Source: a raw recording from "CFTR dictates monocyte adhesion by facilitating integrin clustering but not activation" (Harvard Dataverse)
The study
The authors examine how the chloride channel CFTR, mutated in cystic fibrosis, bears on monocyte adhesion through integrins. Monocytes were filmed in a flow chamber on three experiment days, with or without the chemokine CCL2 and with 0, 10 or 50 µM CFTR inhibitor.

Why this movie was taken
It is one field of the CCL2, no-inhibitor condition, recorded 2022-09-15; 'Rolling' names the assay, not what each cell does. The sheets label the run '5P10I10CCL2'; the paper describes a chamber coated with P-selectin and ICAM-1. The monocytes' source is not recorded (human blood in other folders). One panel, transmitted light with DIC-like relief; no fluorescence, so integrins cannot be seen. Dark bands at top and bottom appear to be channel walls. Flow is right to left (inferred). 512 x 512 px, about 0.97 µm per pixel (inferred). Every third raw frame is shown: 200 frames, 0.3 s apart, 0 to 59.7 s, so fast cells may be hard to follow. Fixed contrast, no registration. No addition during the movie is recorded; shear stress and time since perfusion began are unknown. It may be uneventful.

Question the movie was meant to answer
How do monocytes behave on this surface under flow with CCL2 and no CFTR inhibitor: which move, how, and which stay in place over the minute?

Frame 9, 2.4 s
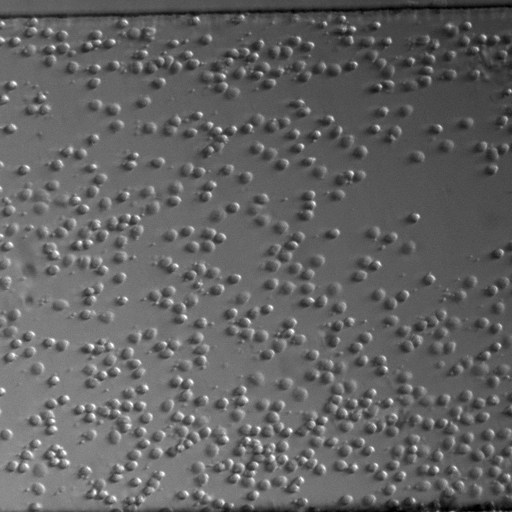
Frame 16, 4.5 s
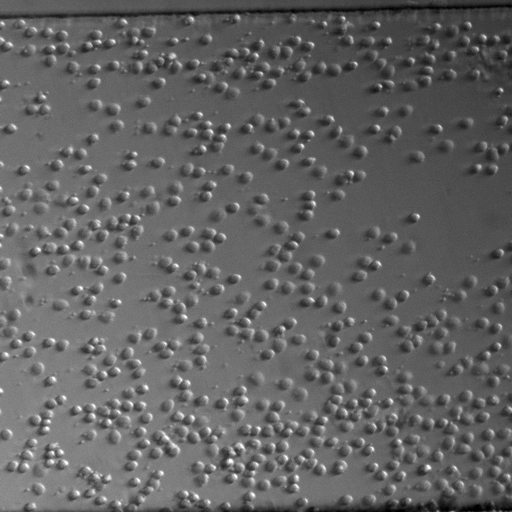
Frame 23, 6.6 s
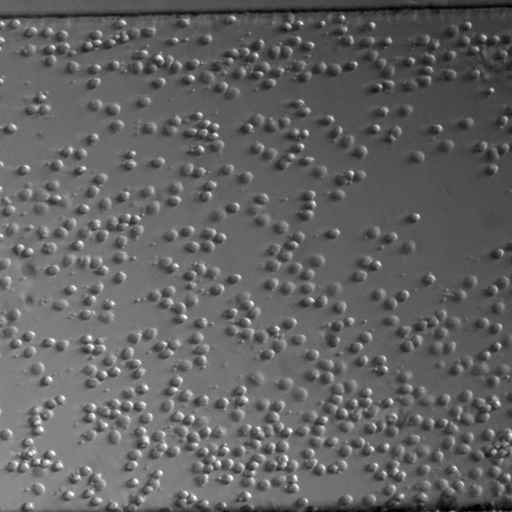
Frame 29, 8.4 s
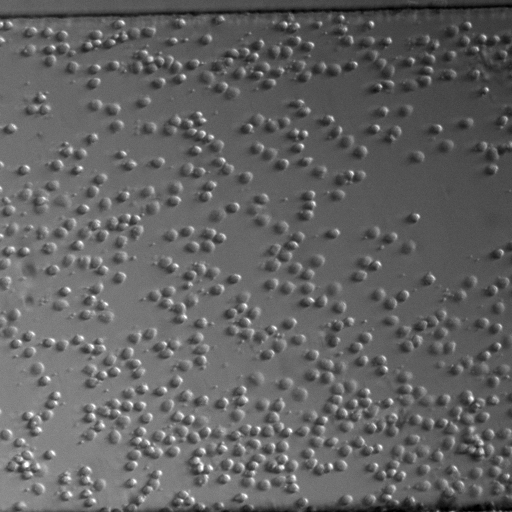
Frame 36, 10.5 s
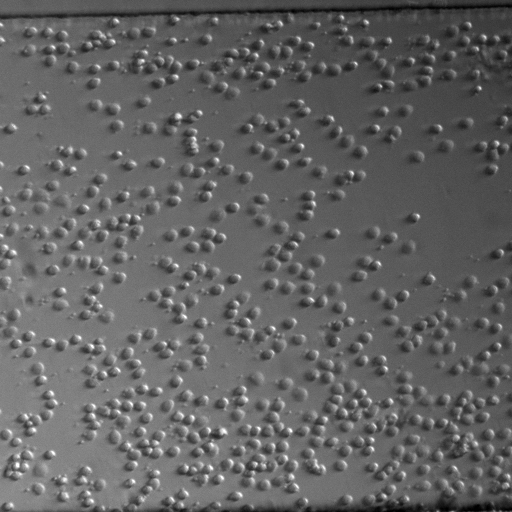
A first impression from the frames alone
A body much smaller than a monocyte seems to creep downstream by itself for most of the minute. The notes treat the small granules as debris or as parts of clusters. In the close-ups, one small, bright body appears again and again in the same lane, each time slightly farther downstream, from about 2.4 s to 58 s. It covers very roughly 90 µm (my reading from the sheets), about 1.5 µm/s. That is a little slower than most rolling monocytes, with no large jumps seen. It seems to slow near the end, when it reaches a held cell. Many other granules nearby stay in place, so stage drift cannot explain it. A small body touching only the floor would need bonds of its own to go this slowly in a stream that carries weakly held cells at tens of µm/s. It could be a platelet, a PSGL-1-bearing cell fragment or a small leukocyte. If so, the surface is sorting more than monocytes, and ligand on the body itself is enough for slow transport. Its identity, and its continuity between the sampled frames, are inferred.

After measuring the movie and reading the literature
A small body rolls alone among monocytes
One particle about 6-7 µm wide, clearly smaller than the monocytes around it, moves along the coated floor by itself for a whole minute at 1.6 µm/s and appears to turn as it goes, so it is probably a small leukocyte or a rounded cell fragment that rolls.

What cannot be tested comes first: these movies have no marker, no blocked ligand and no uncoated floor, so what holds this body to the surface, and what it is, remain inference.

The observation itself stands. One body, in one movie, is followed through 200 of 200 frames as a single unbroken line, and a blind tracker returns the same track. It travels 95.6 µm at 1.60 µm/s with no step above 2.0 µm, and slows to 0.5 µm/s on reaching a held cell. It is slower than 136 of 143 tracked cells. Its short axis is 6.9 µm against 9.1 µm for monocytes in the same movie, so it is small but not granule-sized.

It also appears to turn. A speckled face comes up and returns, and over the full track its appearance repeats at 18.75 µm of travel (p=0.003-0.007 for five mask sizes), the circumference of a 6 µm sphere. Ordinary cells put through the same test repeated at 27-35 µm in 31 of 46 significant cases and at 16-21 µm in 1 of 46. Three results weaken this. The first half of the track does not show it (p=0.28), and the second half carries it (p=0.010). The open lane alone is significant only with a narrow search window. The measured width predicts about 22 µm. I call rolling likely, not proven.

It is not a relay of particles, and the only cell that stays alongside shows no step correlation (r=0.06). Could the handling of the data have made it? Every third raw frame is shown, but steps of at most 2 µm are far below the body's width and about a ninth of a turn, so aliasing is unlikely. No projection or averaging in depth was applied. The view from above cannot show floor contact. Background subtraction was used for tracking, but the body is plain in unprocessed frames.

The ordinary explanation is a small leukocyte or rounded fragment in an enriched, not pure, preparation; a related paper used negative selection. Other small-looking rollers exist in all four other movies opened, but only 2 of 14 testable small bodies turn at a short distance, so I claim no class of 6 µm rollers. That 'the surface sorts more than monocytes' is not shown. Smaller granules also creep, for reasons these data cannot separate.

The nearest paper opened, PMC4928115, has neutrophils and Th1 cells rolling on P-selectin. What is left is one unlabelled case, useful as a caution that rolling counts may include bodies that are not typical monocytes. The source paper could not be opened; its record does not mention this.

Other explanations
1) Several particles taking turns: excluded at the 0.3 s sampling.
2) Towed or pushed by a rolling monocyte: about 5%. The one cell that stayed alongside (19-29 µm, frames 72-200) shows no step correlation (r=0.06, shifted-null SD 0.11; -0.2 in 10-step windows). A tether invisible in DIC cannot be ruled out.
3) Drift or splicing: excluded.
4) Single platelet: about 3%; 6-7 µm is too large (established knowledge).
5) Platelet aggregate or apoptotic/lobed fragment: about 25%, overlapping with 'fragment' above. The speckled, lobed face favours it.
6) Slow non-specific drag or sliding of debris: about 15%. The failed first-half rotation test leaves room for it; the required uncoated or blocked control is missing.
7) Ordinary monocyte, partly masked or at the small end of the range: about 10%. It looks sharp and its turning distance is unusual (1 of 46 cells), but the 0.76 axis ratio is not extreme.

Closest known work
Nearest opened: PMC4928115, mouse neutrophils rolling on P-selectin, with tether breaks, microjumps and slings that rotate with the cell; it states that Th1 but not naive CD4 lymphocytes form slings and tethers when rolling on P-selectin. Same: rotation while rolling; a lymphocyte on this ligand. Differs: normal-sized labelled cells. What is left as new is only one unlabelled 6-7 µm roller in a monocyte preparation.
PMC13685610 (opened): monocyte isolation by negative selection; says effector T cells roll through PSGL-1. No small rollers in passages read.
PMC5663538 (opened): rolling persistence of cell subtypes on P-selectin; tracks contours above 5 µm and lists cell size as a factor. No small contaminant class in passages read.
PMC6722823 (opened): sulfatide liposomes and platelets with P-selectin. No slow rolling of a small body in passages read.
Ligand-coated microspheres and platelets rolling on P-selectin are recalled knowledge; searches 19, 20, 26 and 31 found no open paper to test it against.

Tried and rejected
Rotation scripts failed on library arguments or NaN values (12 and 22 in part) and were rerun (25, 30, 39). The first-peak rule of a check scattered widely (one movie's cells had a median of 21.8 µm), so a check used a global peak with a shuffle test on 75 cells. Split-half test of the body's rotation: failed in frames 1-100. Static size masks merged the body with neighbours in frames 85-109; replaced by moving masks. Repeat of a short turning distance in other small bodies: mostly failed. Co-moving test for granules: uninformative against shifted controls. Excess of small moving objects in the two CCL2 fields (45 and 48 against 8, 6 and 6): rejected as a CCL2 effect, since chamber and debris are confounded. A weak second similarity rise near 35-38 µm is not relied on.

